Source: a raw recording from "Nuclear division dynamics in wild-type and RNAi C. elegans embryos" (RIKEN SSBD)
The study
A collection of 3D time-lapse DIC recordings of early C. elegans embryos, either wild type or with one gene silenced by RNAi, made to measure nuclear division dynamics.

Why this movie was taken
It is one of several wild-type (N2) recordings in the collection, with no gene silenced; nobody chose it for what it shows, and it may be uneventful. Imaging is label-free DIC, so there is no fluorescent marker and grey levels do not report any molecule. The six panels are six focal planes of the same embryo, 3.5 µm apart, in reading order (top row left to right, then bottom row), so a nucleus can pass from one panel to the next. The caption gives 0.158 µm per pixel; frames were also shrunk, and whether this figure allows for that is not stated. There are 180 frames, 40 s apart, from 0 to 119.3 min of recording; time since fertilisation is not recorded. Anterior is not marked. Each frame was divided by its median brightness, so brightness cannot be compared between frames. Six frames are missing and appear black. Depths outside the six planes are not shown, and whether focus stayed fixed relative to the embryo is not stated.

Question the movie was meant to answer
When and where do nuclei divide in a wild-type early embryo over the recording?

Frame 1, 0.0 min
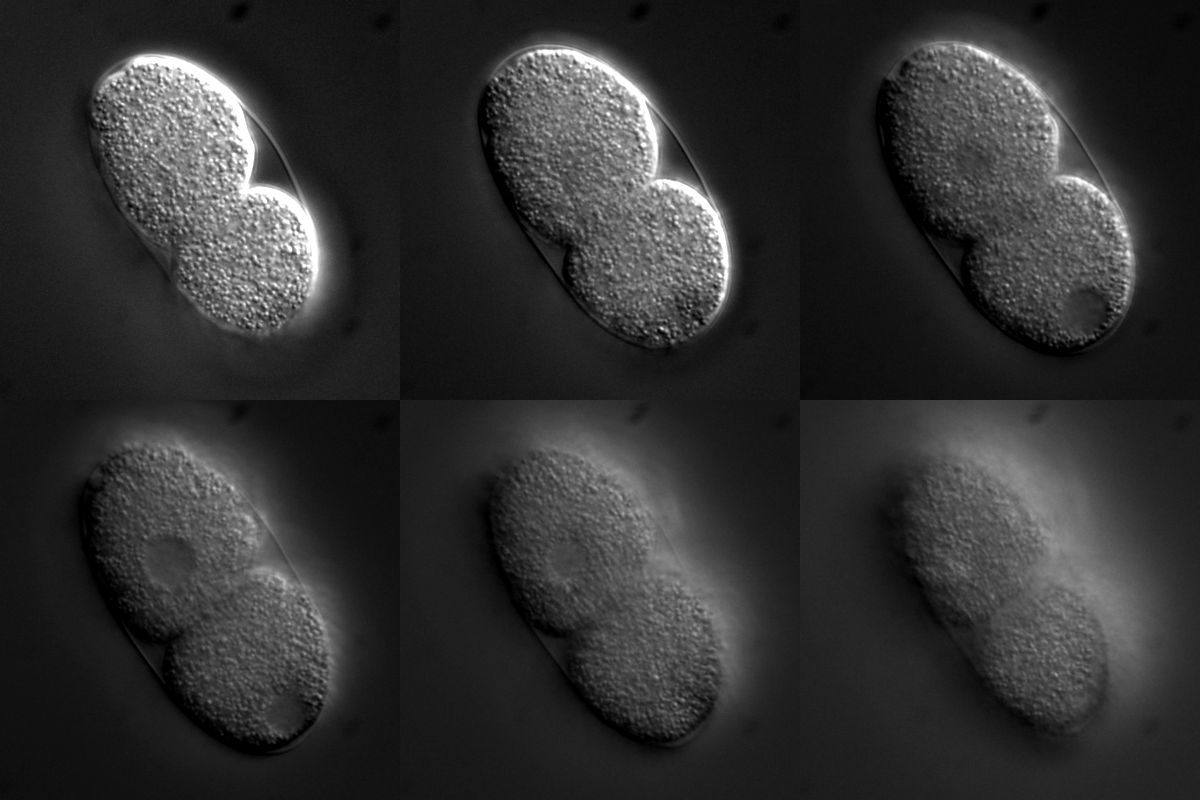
The system is an early *C. elegans* embryo inside its eggshell. Its cytoplasm is packed with yolk granules and lipid droplets, which give DIC its grainy texture, while nuclei exclude them and appear as smooth discs. In wild-type embryos, egg and sperm pronuclei form after meiosis. The sperm's centrosomes cue the cortical actomyosin to flow anteriorly, sorting PAR proteins into opposing domains. The pronuclei then meet, and the first spindle divides the zygote unequally into a larger AB and a smaller P1, whose descendants divide on different schedules. This recording follows when and where those divisions occur without any gene silenced.

The embryo looks like two cells but is more likely a single zygote at pseudocleavage, a transient contraction of the cortex that normally relaxes without dividing the cell. Deep notches pinch it from both sides, yet granular cytoplasm seems continuous between the halves, with no clear membrane across. One nucleus presses against the far end of the smaller half, as expected of a sperm pronucleus at the posterior cortex; the other lies deeper, in the larger half toward the constriction, probably the egg pronucleus on its way posteriorly. A true two-cell embryo would usually have more central nuclei. If the furrow regresses and the pronuclei meet, this reading holds.

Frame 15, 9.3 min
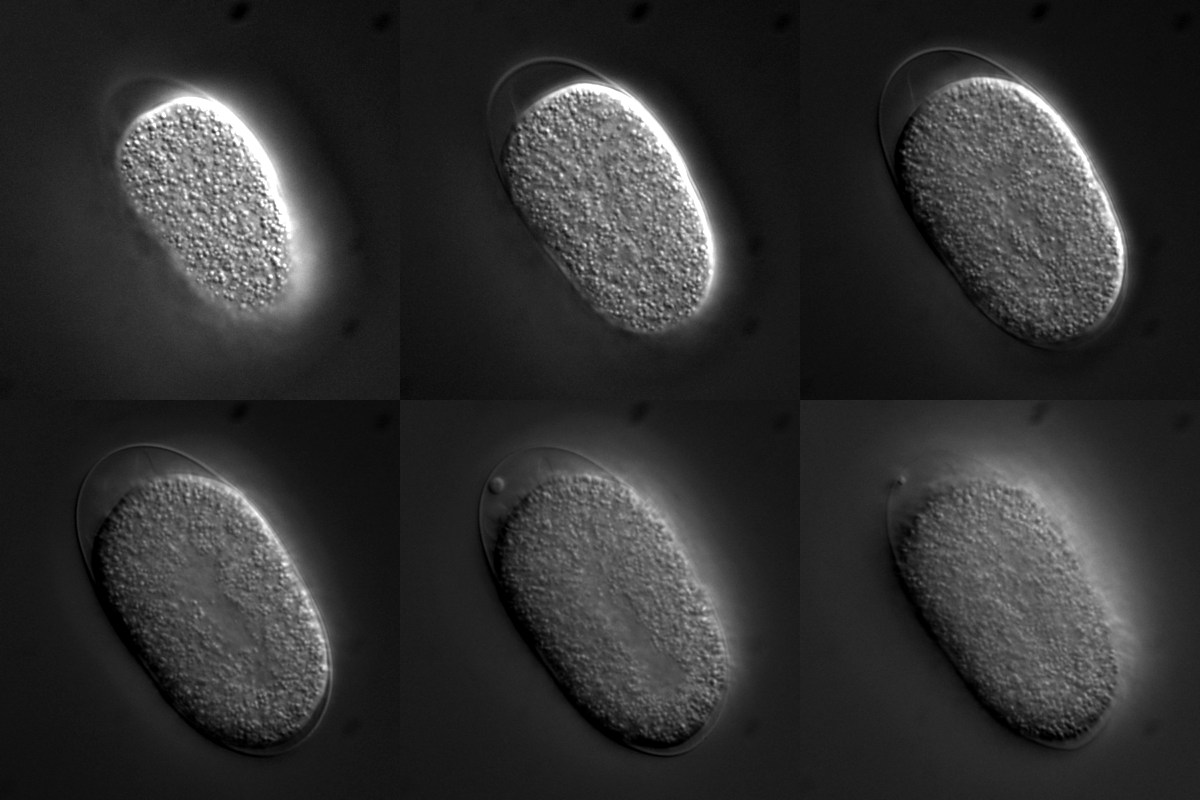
The embryo is one zygote, confirming the pseudocleavage reading, and it has now entered its first mitosis. The cortical furrow relaxed mostly between 1.3 and 3.3 min, leaving only a shallow dent, as expected when actomyosin tension falls. Meanwhile the egg pronucleus crossed into the smaller half, and by 3.3 min the pronuclei had met there. In other work, microtubules from the sperm centrosomes and dynein drive this migration, then centre and rotate the pair. Here the joined pronuclei were central by 4.7 min.

The nuclear discs faded by 8 min, marking envelope breakdown. A granule-free zone now runs along the long axis, with its far ends at different depths: probably a tilted spindle and its asters excluding yolk, in late metaphase or early anaphase. No cleavage furrow has formed.

A small round body, probably a polar body, sits in the gap that opened beneath the eggshell opposite the sperm pronucleus's starting end, supporting that end as anterior.

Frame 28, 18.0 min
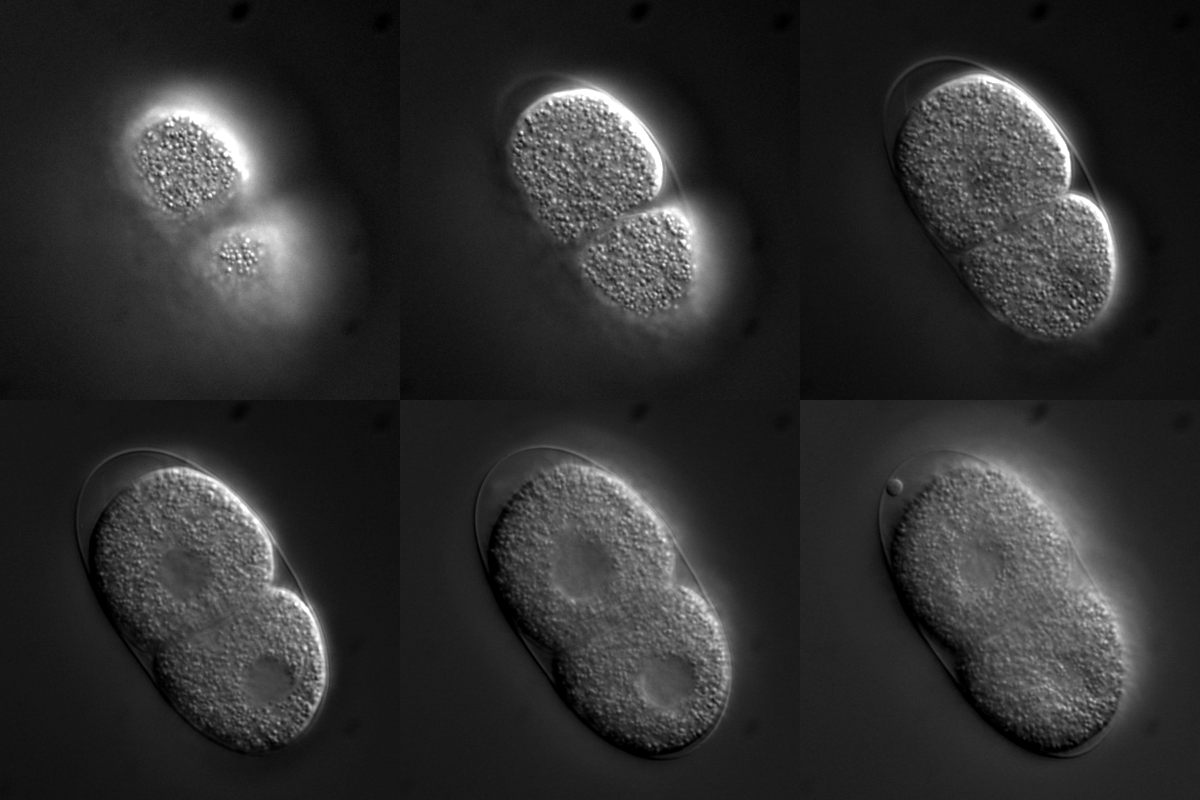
The zygote has completed its first division, producing a larger anterior AB cell beside the polar-body end and a smaller posterior P1, both now in interphase. The cortex began to furrow by 10.7 min, supporting the earlier reading of a spindle near anaphase. The notch cut in fastest from one side, and by 13.3 min a boundary crossed the embryo in the upper planes. Such lopsided closure is known in wild-type zygotes, where the actomyosin ring contracts unevenly around its circumference. Unlike the pseudocleavage furrow, this one persists, and a membrane now separates the cells.

Daughter nuclei became distinct discs by 15.3 min and are larger by 18.0 min, as envelopes reform and nuclei import protein while chromatin decondenses. Both are clearest in the fourth and fifth planes. The unequal cell sizes fit a spindle drawn posteriorly by stronger cortical dynein pulling under PAR control, although those forces are not visible here. Neither cell shows a new spindle yet.

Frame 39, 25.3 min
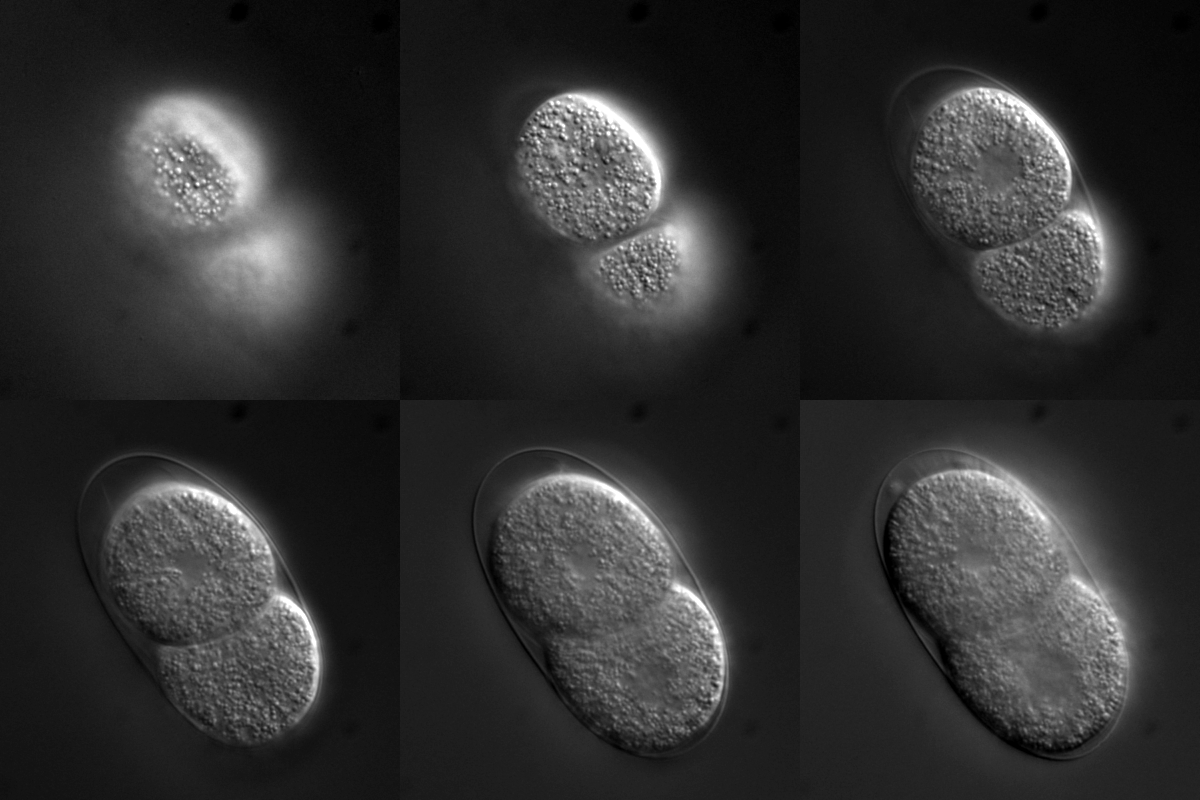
AB has entered mitosis ahead of P1. Both nuclei stayed distinct through 22.7 min, but AB's disc had lost its sharp edge by 24.0 min, marking envelope breakdown, while P1's was still clear in the two deepest planes. By 25.3 min only a diffuse clearing remains in P1, so its envelope is probably breaking down too, although P1 has also shifted deeper in the imaged stack, and its nucleus may be partly out of range.

In other work, this lead of about two minutes follows from PAR-dependent enrichment of PLK-1 and CDC-25.1 in AB, plus slower DNA replication in P1.

AB has rounded up and bulges into P1, as expected when its cortex stiffens in mitosis. Granule-poor zones lie near its centre from the third to the sixth plane, probably spindle and asters excluding yolk. Their stacking suggests a spindle steeply tilted through depth, roughly transverse to the long axis as is usual for AB. Neither cell has furrowed.

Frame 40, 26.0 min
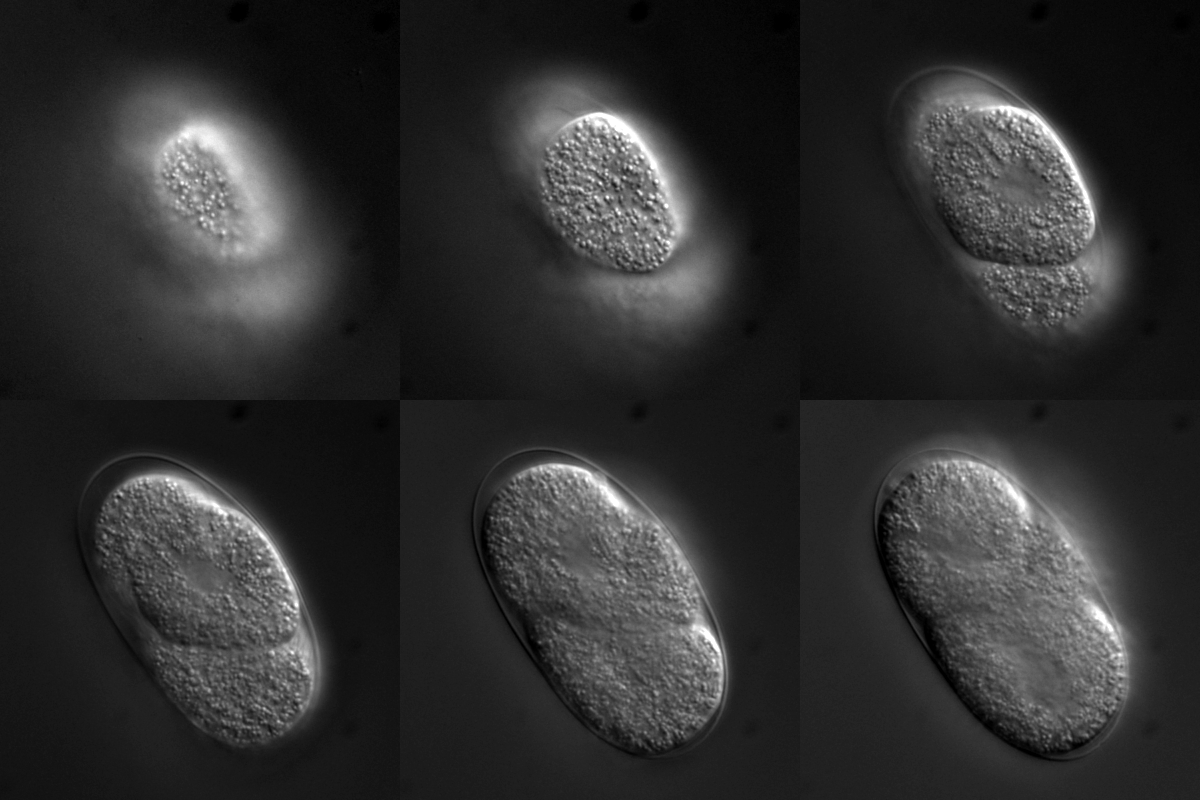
AB is now in anaphase or early cytokinesis, and its spindle axis is skewing. Within 40 s, the half of AB in the upper planes slid toward P1, while the half in the deeper planes moved toward the anterior pole. Their granule-poor zones, probably the two spindle ends, have separated in the same directions. A notch now indents AB's flank in the fourth to sixth planes, and a partial boundary separates the overlapping halves in the third and fourth, so the furrow is ingressing but not visibly complete. This supports the earlier reading of a spindle steeply tilted through depth.

In other work, the elongating spindle is too long for the eggshell's width, so AB's daughters are forced askew; cortical flows also contribute. The upper half is therefore the presumptive ABp, marking the future dorsal side, and the deeper one ABa. P1 has left the second plane, probably pushed deeper by ABp. It retains a diffuse clearing and has not furrowed.

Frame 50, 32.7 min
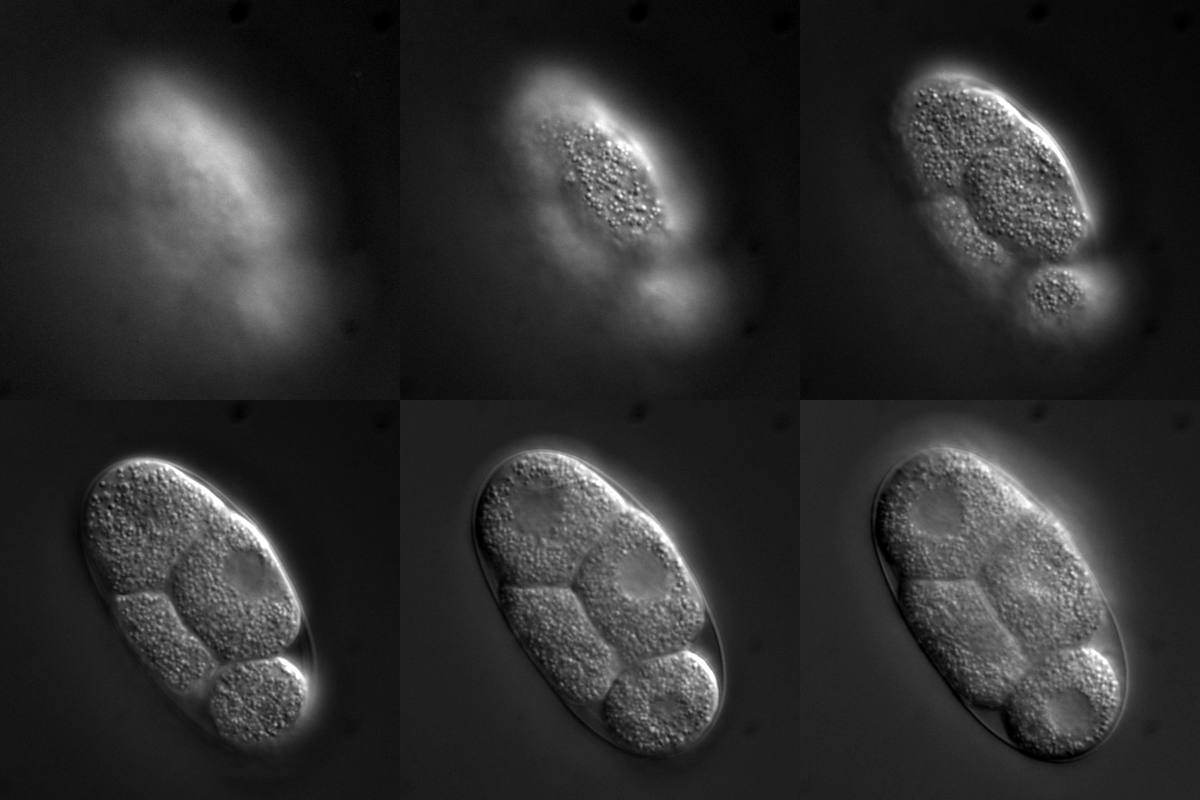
The embryo has reached the four-cell stage with its diamond arrangement, all cells apparently in interphase. AB's furrow deepened into a boundary between ABa and ABp by 27.3 min. P1 was then stretched around ABp's flank, and by 28.7 min a membrane separated it into a longer EMS and a smaller, rounder P2 at the posterior end. This keeps P1's lag behind AB to between one and two minutes and gives another unequal division.

ABa has filled the anterior gap. ABp now lies opposite EMS and touches P2, supporting its earlier identification. In other work, this contact lets P2's APX-1 activate Notch in ABp, while P2's Wnt signal polarises EMS.

Nuclei reformed from about 29.3 min and are now enlarged discs in ABa, ABp and P2. EMS showed a small disc in the deepest plane that has since faded, probably by sinking below the stack, since new mitosis would be too early. ABp has also moved out of the uppermost plane, so the embryo may be rolling, though focus drift could contribute.

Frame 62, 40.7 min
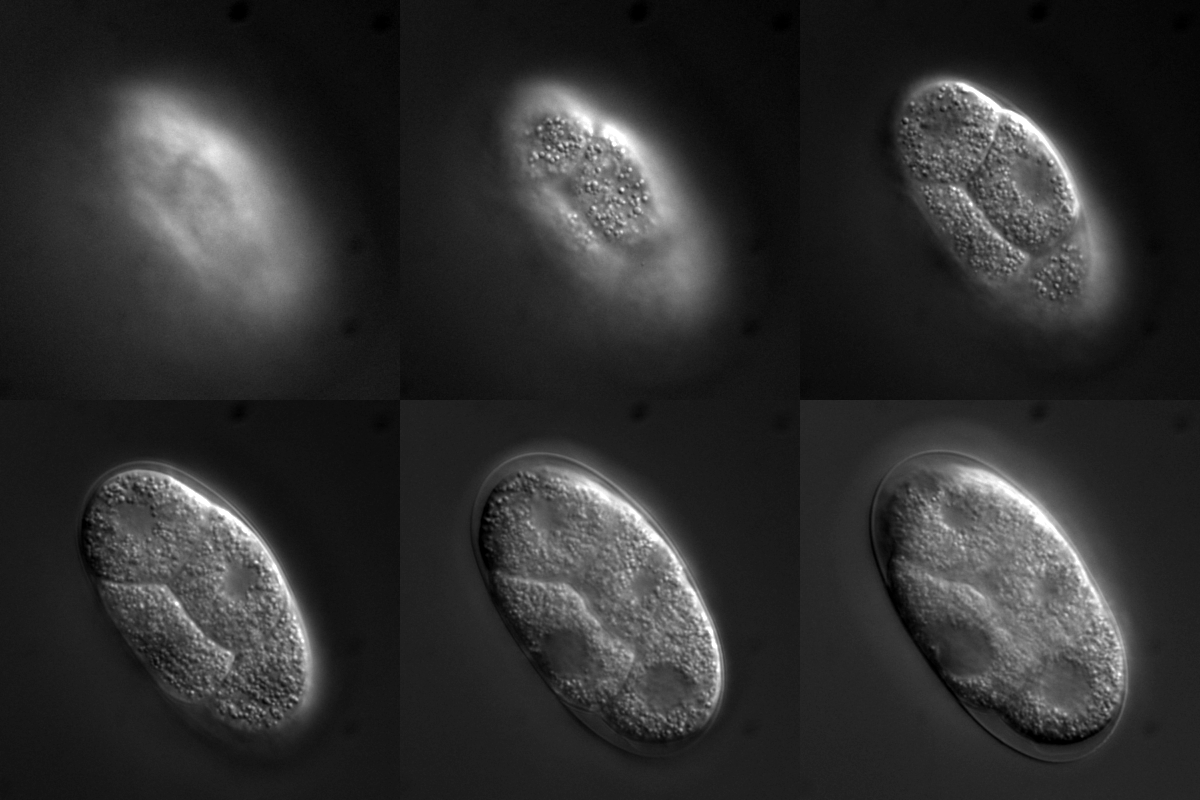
ABa and ABp have probably entered mitosis together, ahead of EMS and P2. Their nuclei remained distinct discs to 38.0 min, then lost clear edges between 39.3 and 40.7 min. In each cell, a diffuse granule-poor zone now spans at least the third to sixth planes, fitting envelope breakdown and a spindle running largely through depth. In this orientation that would be roughly the left–right axis, as expected for these divisions. Neither cell has clearly furrowed. EMS and P2 keep nuclear discs in the two deepest planes, so AB's lead passes to its daughters about 15 min after its division.

EMS's nucleus had indeed been hidden below the stack: it returned to the deepest plane by 35.3 min and then the fifth, without new cells.

During interphase the cells flattened together, closing the ABp–P2 notch, probably through adhesion and lower cortical tension. By 40.7 min the ABa–ABp boundary is sharply notched again in the upper planes, consistent with mitotic stiffening.

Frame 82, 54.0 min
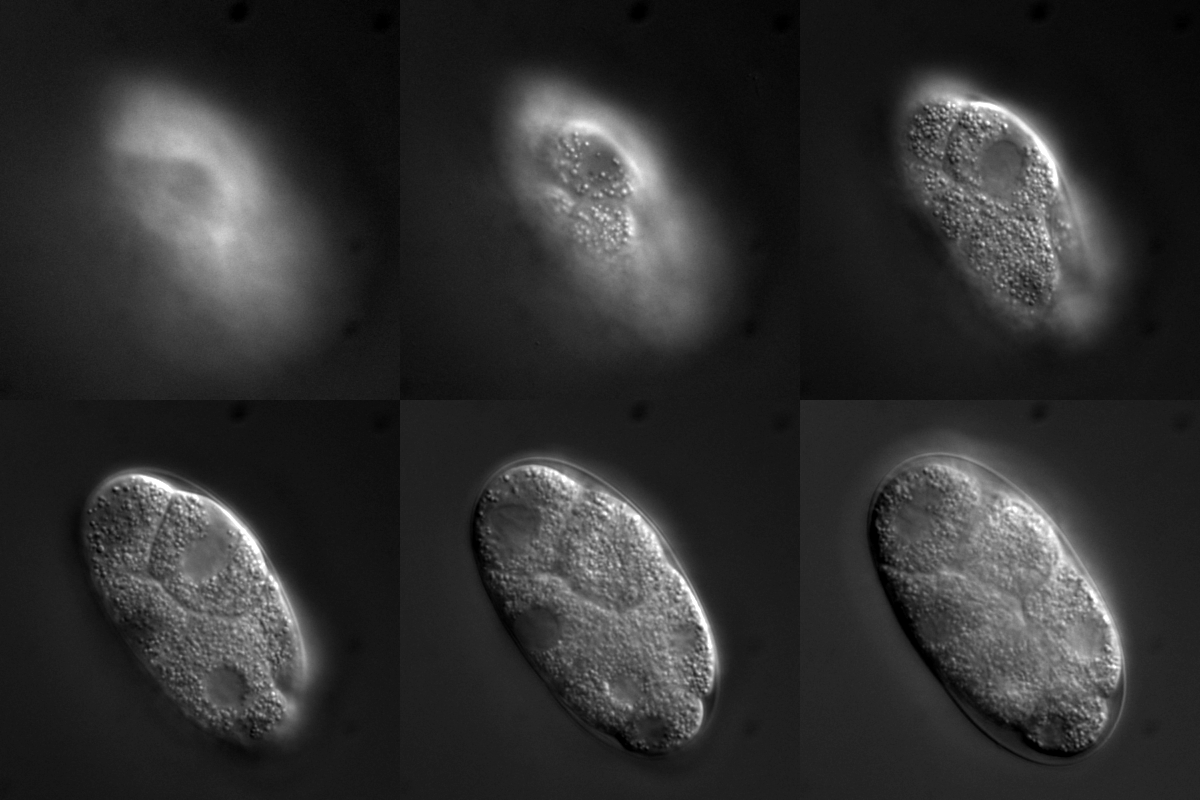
The embryo has probably passed from four to eight cells, with the AB daughters dividing first, then EMS, then P2. Compact new nuclei appeared in the anterior ABa territory and dorsal ABp territory by 45.3 min. Their sisters are not resolved and probably lie below the stack, as left–right divisions running through depth would predict, so I can identify only six nuclei.

EMS had also furrowed by 45.3 min, placing presumptive MS beside ABa and E beside P2. P2 kept its nucleus to 46.0 min and lost its clear disc by 47.3 min. Its furrow notched the posterior flank at 48.0 min, and at 48.7 min a deep cleft already set apart a larger dorsal cell, probably C, from a small P3 at the posterior tip, where a nucleus was visible by 50.0 min. P2 thus cleaved about three minutes after EMS. In other work, Wnt and MES-1/SRC-1 signalling between P2 and EMS orients EMS division and specifies E as endoderm; E's position fits.

By 54.0 min, nuclei have enlarged in the visible AB daughters and E, indicating interphase. P3's small size continues the germline's unequal divisions.

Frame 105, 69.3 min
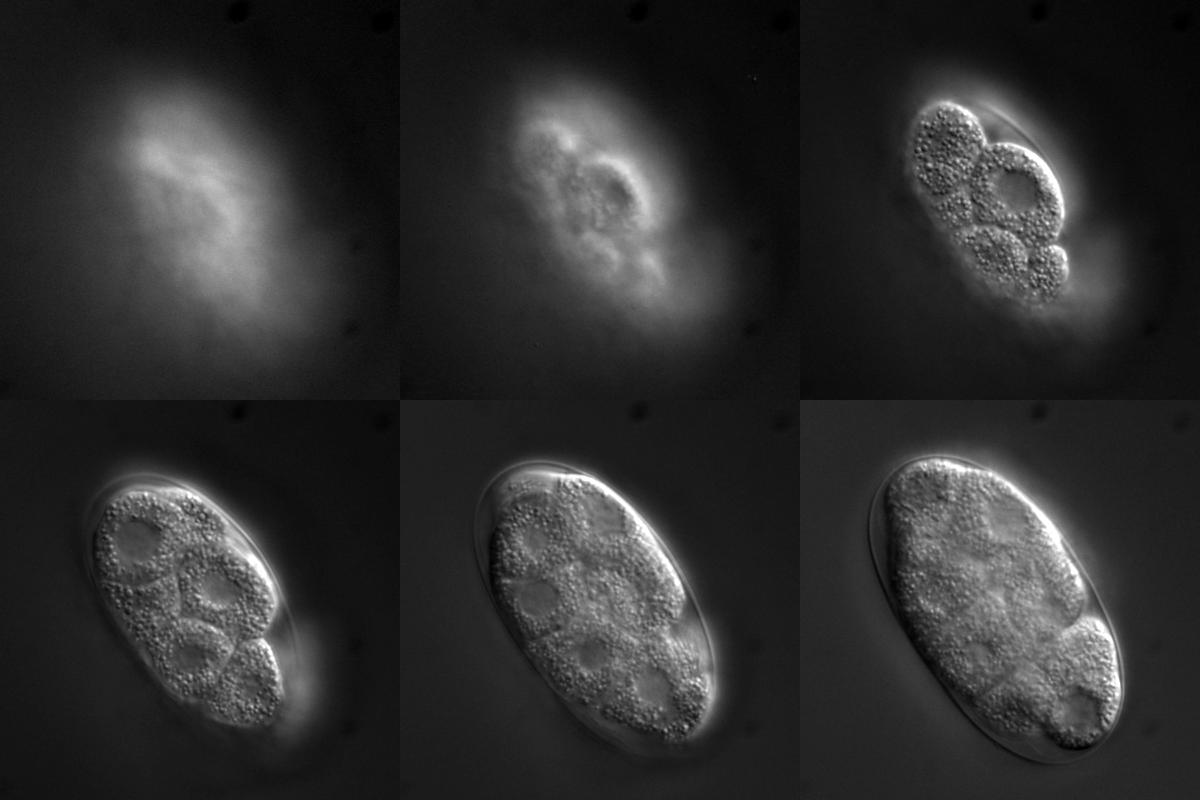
The embryo is probably past eight cells, with division again passing through the AB lineage first and MS and E several minutes later. The AB daughters kept clear nuclear discs to 55.3 min and lost them by 56.0 min; clefts appeared by 57.3 min and smaller nuclei marked their progeny by 59.3 min, about 16 min after the preceding AB round. MS kept its nucleus to 61.3 min, lost it by 62.7 min and showed one compact daughter nucleus by 64.7 min; its other daughter is harder to trace. E followed about a minute later: it stretched without a clear disc at 64.0 min, furrowed at 64.7 min and by 65.3 min had become the two adjoining cells now seen in the upper planes.

Nuclei have enlarged again in several AB descendants and the presumptive E daughters, indicating interphase. P3 probably remains undivided, with a nucleus still near the posterior tip. Beside it, C's nucleus faded around 67 min and the cell rounded up by 68.7 min, so C has probably entered mitosis. In other work, lineage-specific inheritance of cell-cycle regulators helps set these different clocks. The embryo's overall size barely changes, so these cleavages partition existing cytoplasm into smaller cells.

